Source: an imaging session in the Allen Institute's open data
# Motor cortex marks the start of a drink, while noise moves the water

In this session a mouse was meant to earn water by activating one neuron in its motor cortex. It succeeded on its first 30 trials and on about half of all trials. Yet the chosen neurons had little to do with it. Their fluorescence was so dim that random flicker in the light did most of the work, and success fell away as the tissue faded.

The cortex meanwhile was doing something orderly. It barely registered the start of a trial, and gave no burst when the water port arrived. As the mouse began to drink, nearly every recorded cell brightened for about half a second, largely through a signal they all share. Most then subsided although licking went on, while two stayed strongly active until the drink was over. The session suggests that upper motor cortex treats the start of an action differently from its continuation, in an animal whose rewards came largely by chance.

## The cells and the task

The recording follows 19 hand-picked cells, 125 micrometres deep in primary motor cortex, near the top of layer 2/3. This layer receives sensory and other cortical input and passes it to deeper neurons that project to the brainstem and spinal cord. The mouse, a male of nearly eight months, carried the red calcium indicator jRGECO1a under the Thy1 promoter, so the cells are probably excitatory pyramidal neurons. The indicator brightens when a neuron fires, and in such mice its signal halves again within 110 to 180 milliseconds (Dana and colleagues, 2018, PLoS One). The cells were imaged about 19 times a second. Each measurement also includes light from the neuropil, the mesh of axons and dendrites around the cell body.

The mouse sat head-fixed in a tube. After a sound cue, the port stepped towards its mouth whenever one controlling cell was brighter than a fixed threshold. Nine steps within ten seconds made a success, and the next lick released water. A new trial then waited for the cell to fall quiet. After a period of rest, one cell held control for 30 trials. A second held it for 43 trials, and then for 135 more with a lower threshold. These three blocks gave 102 successes in 208 trials, and the mouse collected 101 of the rewards.

In the published version of this task, which used a green indicator, mice raise the controlling cell's activity within tens of trials, and brief bursts bring the port most of the way in the last second (Daie and colleagues, 2026, bioRxiv). This mouse's earlier training is not documented here.

## Nearly every cell marks the start of a drink

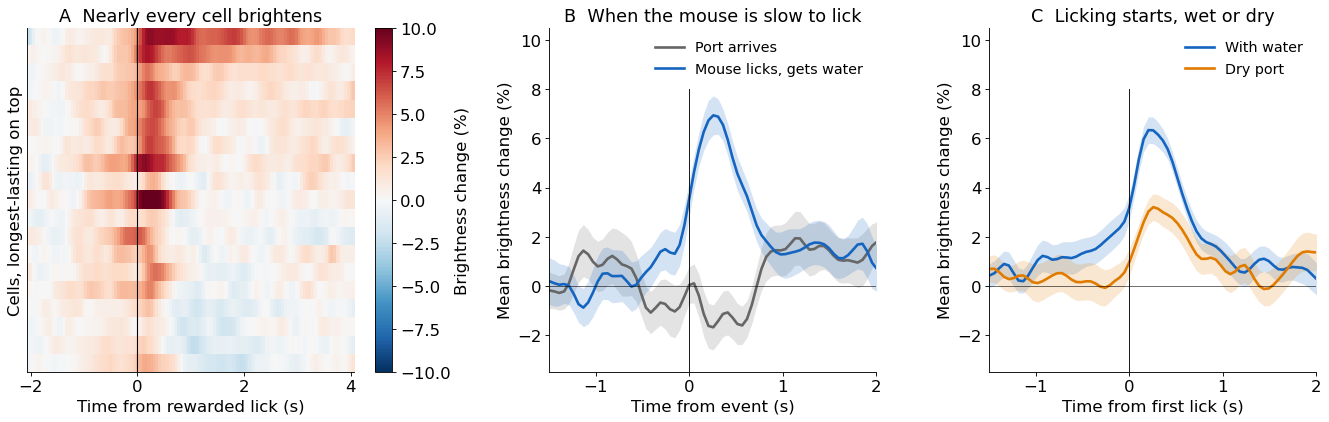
In the half second after the rewarded lick, the cells were on average 4.8% brighter than they had been a couple of seconds earlier (panel A, one row per cell). Eighteen of the 19 rose more than chance allows, and the group as a whole rose on 96 of 100 measurable drinks. About half of the rise came before that lick, partly because on 55 drinks the mouse was already licking the approaching port. The burst peaked about 0.2 seconds after the rewarded lick. It had halved by about 0.6 seconds and was mostly gone by one second.

The size of the burst was stable. Among the 17 cells that never controlled the port, it averaged 4.6 to 4.8% in all three blocks, whether the mouse was winning every trial or fewer than a third. Individual cells ranged from 1 to 11%, and the strong cells of the first block were also the strong cells of the last (correlation 0.79).

The steady size fits a signal tied to the act of drinking. It says little about surprise, because water was always certain once the port had arrived.

## The burst follows the tongue, with or without water

The mouse usually licked within a fraction of a second of the port's arrival, so the two events are hard to separate. On 16 trials it was slow, with a median delay of 2.1 seconds. On those trials the arrival produced no burst (−0.8 ± 0.9%, mean and standard error), and the late lick produced a full one (6.2 ± 0.7%; panel B, where shading is the standard error). Other task events mattered little. The start cue, which came just as the port withdrew, raised the cells by 0.7%. Running out of time had no detectable effect.

Water was not required. The tongue could reach the port two or three steps before the end of its travel, and the mouse sometimes licked it dry. At the start of 36 such bouts the cells rose by 2.7%, against 5.5% when a bout began with water (panel C). The same cells were the strong ones in both cases (correlation 0.80). About half of the gap opened before the tongue touched, perhaps because a bright moment in the tissue helped to bring the port in. Measured from just before contact, the rises were 2.5% dry and 3.8% wet, which leaves only a small and uncertain effect of water.

Water that arrived while the mouse was already licking added a further 1 to 2%. That need not be a reward signal, because licking also quickened, from about four to six contacts a second. Nor was the increase reliably larger than the change in the middle of dry bouts.

The probable source is a mixture of the command to start licking and the touch of the tongue on the port. Other work shows that the tongue and jaw region of motor cortex receives a strong projection from the matching sensory cortex, and encodes the direction of licks (Mayrhofer and colleagues, 2019, Neuron). Whether these cells lie in that region is unknown. A brief rise in arousal, or a shift of posture at the start of a drink, could also contribute, and neither pupil size nor body movement was available to test this.

## Much of the burst rides on a signal that all the cells share

Eighteen brightening cells need not mean eighteen firing neurons. Even when the mouse was not licking, all 19 rose and fell together, by about 3%. This one common pattern made up about 60% of the variation that was not noise, both at rest and during the task. The cells that carried it most strongly between drinks had the largest bursts (correlation 0.82). Their share of it during the earlier rest period also predicted their bursts (0.68).

The start of a drink therefore engages a pattern that the tissue already produces at other times. Much of it is probably neuropil, reporting the summed activity of many incoming and local fibres. A uniform glow is not the whole explanation, however. The cells' shares of the common signal differed about twofold, while their bursts differed about eightfold. Some cells may add spikes of their own, or lie among more fibres driven by licking.

Movement of the brain seems to be a minor part. The tissue slid sideways by less than half a micrometre during drinking, and also shifted slightly in depth. Judged by the effect of movements at other times, these shifts could explain up to about a fifth of the burst. Position was smoothed and logged only once a second, so faster jolts are not excluded.

## Two cells last as long as the drink

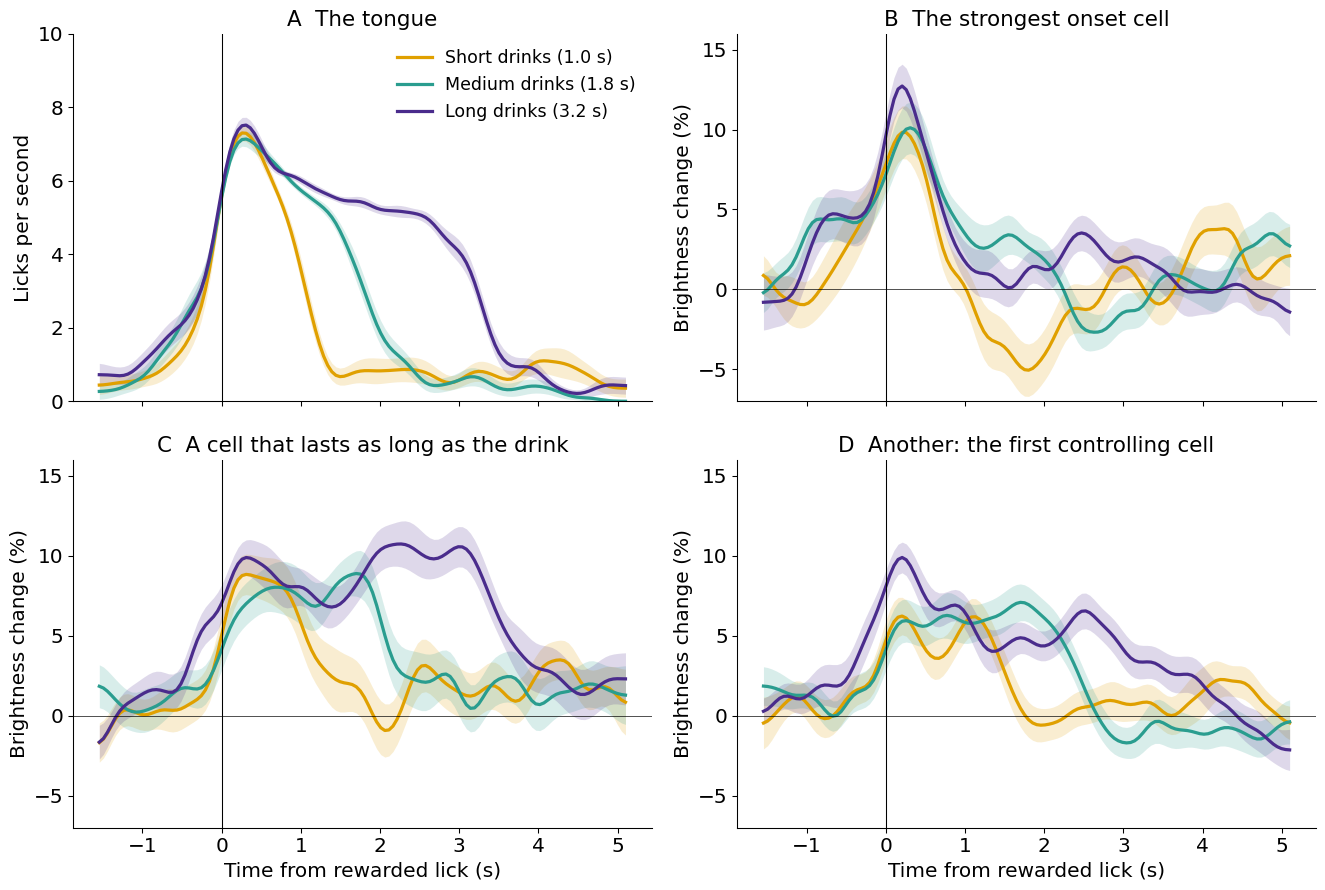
Recorded drinks lasted from 0.3 to 4.2 seconds, although 16 were still going when lick recording paused between trials. This variation separates cells that mark the start from cells that follow the action. The figure groups drinks into short, medium and long. In the 38 longest, the tongue kept almost the same pace through the first two seconds, at 6.3 and then 5.6 licks a second (panel A). Most cells did not keep up. Seventeen of them fell, on average, from about 5% at the start to 0.8% during the next second. The cell with the strongest burst fell from 13% to 1% (panel B).

Two cells stood out by holding a plateau, at 8.1% and 4.6%, whose end moved with the end of the drink (panels C and D). They were halfway back down about 0.4 and 0.6 seconds after the last lick. Their late activity still tracked drink length once the signal shared with their neighbours was discounted (rank correlations 0.49 and 0.29). They are the best evidence here for activity belonging to individual neurons.

The division is one of degree. Two or three other cells showed weaker or less consistent plateaus, and the 17 as a group also followed the drink. Two seconds in, they were 1.2% above baseline during long drinks but 1.8% below it after short ones. A delayed dip may therefore hide some of their continuing response. Still, the cells that persisted in the first block were the ones that persisted in the last (correlation 0.85).

The cells formed no convincing sequence. The five earliest had responses centred 0.17 seconds after contact and the five latest 0.31 seconds after, but the late cells were mostly those that lasted longer. The order of their peaks did not reliably repeat between blocks. The size of the shared burst predicted the length of the drink weakly, if at all (rank correlation about 0.2).

One plausible arrangement is a widespread input at the start of the action, quickly curtailed by adaptation or local inhibition, together with a continuing drive from the moving tongue and jaw that is strongest in a few neurons. This is a guess, and widening blood vessels that absorb light could also cause the dip. The recording cannot say whether the plateau cells help to sustain licking or only report it.

One of the two was the first controlling cell, and its timing was wrong for the job. During the two seconds after the cue, when its activity could bring water, it was about 2% below its own average. It became active once the port had arrived. It kept its plateau, at half the size or less, after control passed to another cell.

## Flicker moved the port

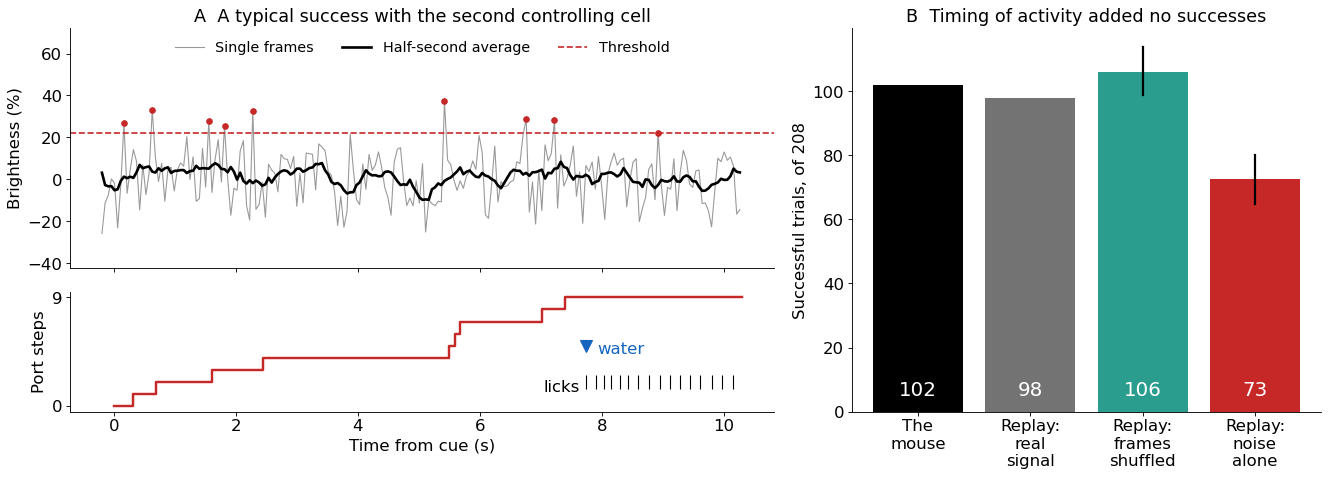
How could a cell that was quiet at the right moment win 30 trials out of 30? About 90% of the variance in each controlling cell's signal was flicker that did not carry over from one frame to the next. The flicker was nearly independent between cells, and its variance scaled with brightness, as expected when few photons are being counted. It measured about 13% of a cell's brightness, against 4 to 5% for the slower biological signal.

The port responded to single frames. For the second cell, nearly nine in ten excursions above threshold lasted just one frame. In the typical success shown in panel A, isolated bright frames move the port while the cell's half-second average stays well below threshold.

Replaying the recorded light through the port's control rule reproduces the outcome of 198 of the 208 trials, and gives 98 successes (panel B). With the frames shuffled within half-minute stretches, which destroys any well-timed activity, the replay gives 106 (95% range 99 to 114). Artificial noise around the cell's slowly changing brightness gives 73, including all 30 of the first block. A signal averaged over half a second, which suppresses the flicker, gives only nine at the same thresholds, and none for the second cell.

Biological fluctuations did help, by lifting the noise closer to threshold. The second cell also had real events of its own: 11 large transients, averaging 27%, in the 26 minutes of the last block. Each moved the port two to eight steps, and all 11 trials succeeded. The block's other 49 successes came without one.

The reason for the weak signal is uncertain. The session record lists excitation at 920 nanometres, and this indicator is known to respond poorly at 900 and well at 1,040 (Dana and colleagues, 2016, eLife). That would fit, but the record was generated automatically and may not give the true setting.

## Licking probably helped the port through its last steps

Behaviour seems to have reached the port by one route. The second cell took part in the burst at the start of drinking, and it did so before it controlled anything, rising by 6.0% in the first block. Once it held control, licking a port that had almost arrived could help to pull it in.

With the port one or two steps short, it advanced at 1.7 steps a second just after a lick, and at 0.7 otherwise. That is a 2.4-fold difference (95% range 1.6 to 3.4), and it held within single trials. In 42 of this cell's 72 successes, the tongue had touched the port in the half second before arrival. Licking did not detectably speed the port under the first cell, whose threshold was low enough for noise to cross it often anyway.

The likely loop runs from the approaching port to licking, from licking to brighter cortex, and from there to another step. Looking only at the moments before reward, one could mistake this for learned control of a neuron, although it needs only a response that the cell already had. Its total effect was small, because such licking occupied only about half a minute of the session. A general rise in arousal could also have produced both the licks and the steps.

## The cells faded, and no learning was detectable

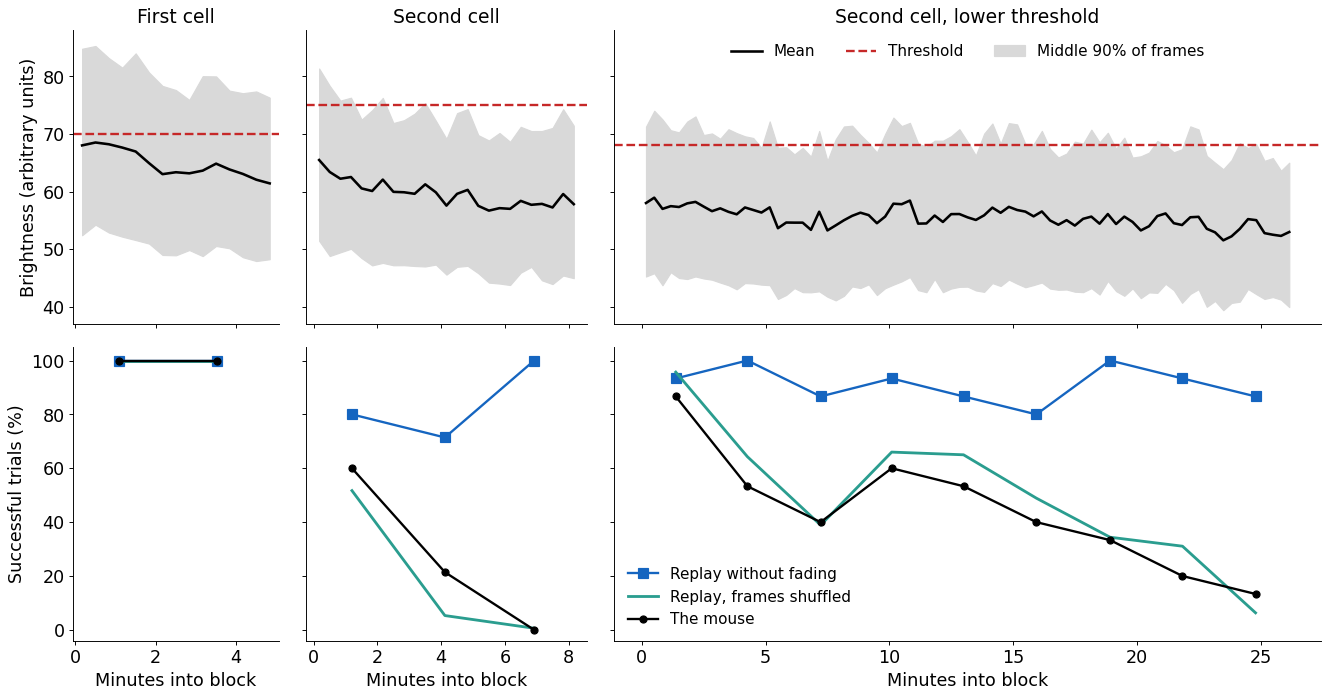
Every cell dimmed. Over the 95 minutes from the main rest recording to the last trial, the median cell lost 34% of its brightness (range 21 to 40%). The thresholds stayed fixed within each block, so the task grew steadily harder (upper row). In both of the second cell's blocks, the threshold began 17 to 18% above its mean brightness and ended 29 to 30% above.

Performance followed (lower row). Under the first cell, the median time to success lengthened from 2.1 to 3.9 seconds. In the second block, the mouse won nine of the first 15 trials and none of the last 14. Lowering the threshold restored success for a while, but across thirds of the final block it fell from 60% to 51% to 22%. Shuffled frames reproduce this decline. With brightness held at each block's starting level, the replay gives the second cell 159 successes in 178 trials, against the 72 actually achieved.

The mouse had not simply lost interest. Late in the final block it still licked a median 0.11 seconds after the port arrived, against 0.15 seconds early on. Bleaching of the indicator or a slow optical change is the likelier cause, since the cells also dimmed by 8% during 16 minutes of rest.

The second cell showed no clear sign of being trained. Its activity after the cue had no upward trend over the last 135 trials. In the last second before reward, where published learning appears, it rose from 3.6% to 6.6%, but its neighbours rose with it, as expected when only brighter moments can still win. Its biological fluctuations measured 4.4% in the first third and 4.2% in the last, and its large transients became no more frequent. Between those thirds it dimmed by only 4%, against 9% for the median cell, which could conceal a rise in steady firing. But four cells with no control over the port held up better still.

A reasonable guess is that the circuit had too little to learn from. To strengthen the inputs to one neuron, the brain needs that neuron's firing to predict what happens next. Here most steps of the port followed fluctuations in detected light, which the brain could not sense or produce. This one session, with 19 selected cells, therefore does not show that these neurons cannot be conditioned. It shows what they did with little useful feedback: they brightened together as a drink began, and a few stayed active until it ended.

